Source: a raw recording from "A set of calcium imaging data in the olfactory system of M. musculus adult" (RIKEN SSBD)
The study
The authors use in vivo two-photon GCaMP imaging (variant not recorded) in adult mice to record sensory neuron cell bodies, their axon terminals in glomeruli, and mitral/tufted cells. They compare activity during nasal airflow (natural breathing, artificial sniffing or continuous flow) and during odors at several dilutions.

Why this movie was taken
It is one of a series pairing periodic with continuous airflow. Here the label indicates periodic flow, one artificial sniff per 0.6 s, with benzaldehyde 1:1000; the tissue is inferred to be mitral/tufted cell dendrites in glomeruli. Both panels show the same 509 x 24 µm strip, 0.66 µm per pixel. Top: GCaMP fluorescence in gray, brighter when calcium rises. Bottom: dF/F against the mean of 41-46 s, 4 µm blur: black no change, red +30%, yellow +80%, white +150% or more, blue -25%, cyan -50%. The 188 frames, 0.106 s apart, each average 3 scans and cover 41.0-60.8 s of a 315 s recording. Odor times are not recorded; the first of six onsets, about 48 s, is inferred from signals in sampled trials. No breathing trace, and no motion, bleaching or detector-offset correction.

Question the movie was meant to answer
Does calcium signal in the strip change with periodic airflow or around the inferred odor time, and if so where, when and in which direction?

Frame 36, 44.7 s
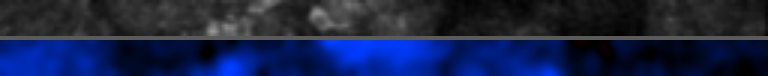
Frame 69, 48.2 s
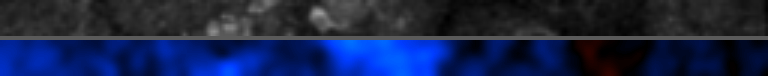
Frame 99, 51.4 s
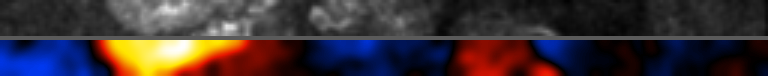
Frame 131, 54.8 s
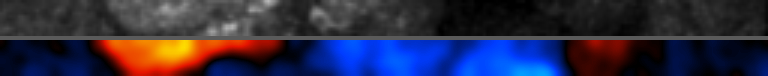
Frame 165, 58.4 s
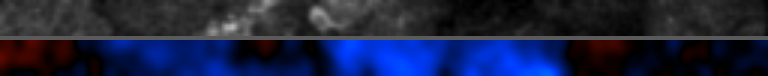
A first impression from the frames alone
A shared missed beat near 50.3 s precedes a half-cycle phase switch of the strongest domain. Seen: the kymograph line through the strongest domain saturates in two bursts, near 49.1 and 49.7 s. It falls to about +30% near 50.3 s, when the next sniff-spaced burst was due, and is back above +150% by 50.5 s. The airflow domain misses its rise at the same time, and the flank and patch collapse between 50.0 and 50.5 s. Before this gap the bursts fall at the times expected for airflow-domain peaks. After it the pulses fall in that domain's troughs. Inference: one brief, strip-wide quench may have reset the output phase, for example strong feed-forward inhibition followed by rebound. A change in arrival phase as odor concentration settles, or a disturbed sniff, could look the same. The notes report the later offset but not that it starts at a shared failed beat.

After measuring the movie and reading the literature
Odor-evoked dip, not a missed sniff beat
In one recording, the brightest odor-responsive patch of a mouse olfactory bulb dips about 1.5 seconds into its response and then pulses out of step with the artificial sniffs, but a similar dip occurs with steady airflow, so a skipped sniff beat is not needed to explain it.

This is one trial: the other five presentations, valve times and pump trace were unavailable, so no cause is established.

The strip crosses several glomerular domains of a mouse olfactory bulb. Pulsed air drives calcium at a 0.600 s period, and bright spots beside the strongest odor domain follow it throughout; they serve as the sniff clock.

The dip is real. The strongest domain bursts at 49.05 and 49.68 s, falls to +113% at 50.32 s and is back near +400% by 50.64 s. The offset is real but narrower than claimed. None of 13 baseline beats lies more than a quarter cycle off; 12 of 12 beats do at 50.4-57.5 s, but only the first 3 are near half a cycle, and the rest drift from -0.39 to -0.26. Averaging, smoothing, motion and clipping cannot produce opposite phases in neighbouring pixels.

A shared failed beat does not hold. A small early beat occurs at 50.10 s. The spots beat on time and the third domain falls slowly. The airflow domain loses one beat but resumes on its old schedule at 50.89 s. In the one continuous-flow movie available, with no 0.6 s rhythm, the same domain bursts at 49.06 and 49.73 s and dips at 50.24 s before a smooth plateau. A pulsed sniff is therefore not required for the dip. It does shape it: in the periodic movie the dip is shallower, about 0.07 s later and preceded by the extra peak.

Sniff coupling then changes in the domains that stay excited. The strongest inverts for 3 beats and the third for 2 of 2, before the third returns in phase while suppressed; airflow, flank and spots do not invert (0 of 12, 10 and 11 beats). I infer that sustained drive alters the sign or timing of sniff modulation. Offset and level correlate (Spearman 0.88), but the beats are serially dependent and the offset is still -0.28 at baseline level, so level alone is insufficient. Local inhibition with rebound, saturated input and mitral phase advance all remain, as does a transient in odor delivery.

The record has no paper text and the likely source, Iwata et al. 2017, could not be read. The nearest paper opened, PMC7378796, reports graded mitral phase advance with odor drive and inhalation-linked hyperpolarization in tufted cells; PMC8059884 reports adapting, suppressive and biphasic responses over inhalations. What is left is a larger, brief inversion within one response. The proposed reset is not supported.

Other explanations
1. Strip-wide feed-forward inhibition resets output phase (first reader). For: dip and rebound precede the antiphase beats; several regions are low near 50.3 s. Against: spots on time, third domain falls slowly, airflow domain keeps its schedule, intermediate beat at 50.10 s, gradual drift afterwards. About 5%. Inhibition and rebound local to the strongest domain remains possible for the dip, about 30%; not tested.
2. Irregular pump pulse. Against: regular spot beats and a dip without pump rhythm. Under 3%.
3. Movement, focus or display. Against: shifts at most about 0.3 displayed px, opposite changes in adjacent pixels, no clipping at the dip. Under 3%.
4. Odor delivery has a transient or two pulses at 49-50 s. For: two bursts about 0.65 s apart in most odor-responsive regions of both movies. Against: continuous flow shows no 0.6 s component before odor or after 50.7 s, which excludes sustained pulsing but not a transient. About 30%; untestable without valve times.
5. Saturated sensory input reduced further by each sniff. For: inversion in the two sustained domains. Against: offset outlasts the high level. About 25% as mechanism.
6. Graded mitral phase advance with strong drive (PMC7378796). For: direction and gradual return. Against: published shift about 60 ms, here 160-300 ms. About 30% as mechanism.
7. Two dendrite populations swapping dominance. Against: 8 sub-regions alike; mixed neuropil cannot be excluded. About 10%.
Mechanism percentages overlap and are judgement.

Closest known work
Nearest: PMC7378796 (opened). Sniff-locking by whole-cell recording and imaging; putative mitral cells advance in a graded way with stronger odor excitation (206.7 vs 268.6 ms after inhalation), tufted cells do not and show early inhalation-linked hyperpolarization. Same: phase advance under strong drive, sniff-locked inhibition. Left as new: a larger shift in a domain signal, near half a cycle for three beats within one odor response, in one trial.
PMC8059884 (opened): glomerular glutamate and M/T calcium; successive inhalations give adapting, facilitating, suppressive and biphasic responses; concentration can add a tonic component. Differs: no sign flip against a sniff clock in the passages read.
PMC6597857 (opened): artificial inhalation, GCaMP6f; inhalation-linked suppression in 9% of mitral and 2% of superficial tufted odor pairs. Differs: no within-trial switch in the passages read.
PMC4672005 (opened): awake M/T units, benzaldehyde among the odors; adaptation over sniffs reduces responses and delays them by 4-24 ms. Differs: small and opposite in direction.
PMC3027679 (opened): rat M/T respiratory patterns change with nasal flow rate. Differs: between flow conditions.

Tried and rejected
Clean missed beat: 50.10 s peak. Strip-wide quench: spots and third domain. Dip requiring a pulsed sniff: present under continuous flow. Pump irregularity, motion, repeated frames, clipping. Mixed sub-regions: none differ. Sustained odor pulsing under continuous flow: no 0.6 s component, while the same measurement finds it readily in the periodic movie. Phase set by level alone: offset persists at baseline level. A further movie was refused as not listed. A drift-rate fit in a check was malformed and is not used. A check's continuous-flow line was cut off and is not used.
Processing: 3-scan averaging (0.106 s) gives about 5.7 samples per sniff and could blur but not invert a 0.6 s rhythm. Light smoothing and black-level clipping alter amplitudes; they do not explain opposite phases in adjacent pixels. The bottom panel saturates at +150%, so phases come from the gray panel. The excerpt holds only the first odor presentation, which limits the count to one.

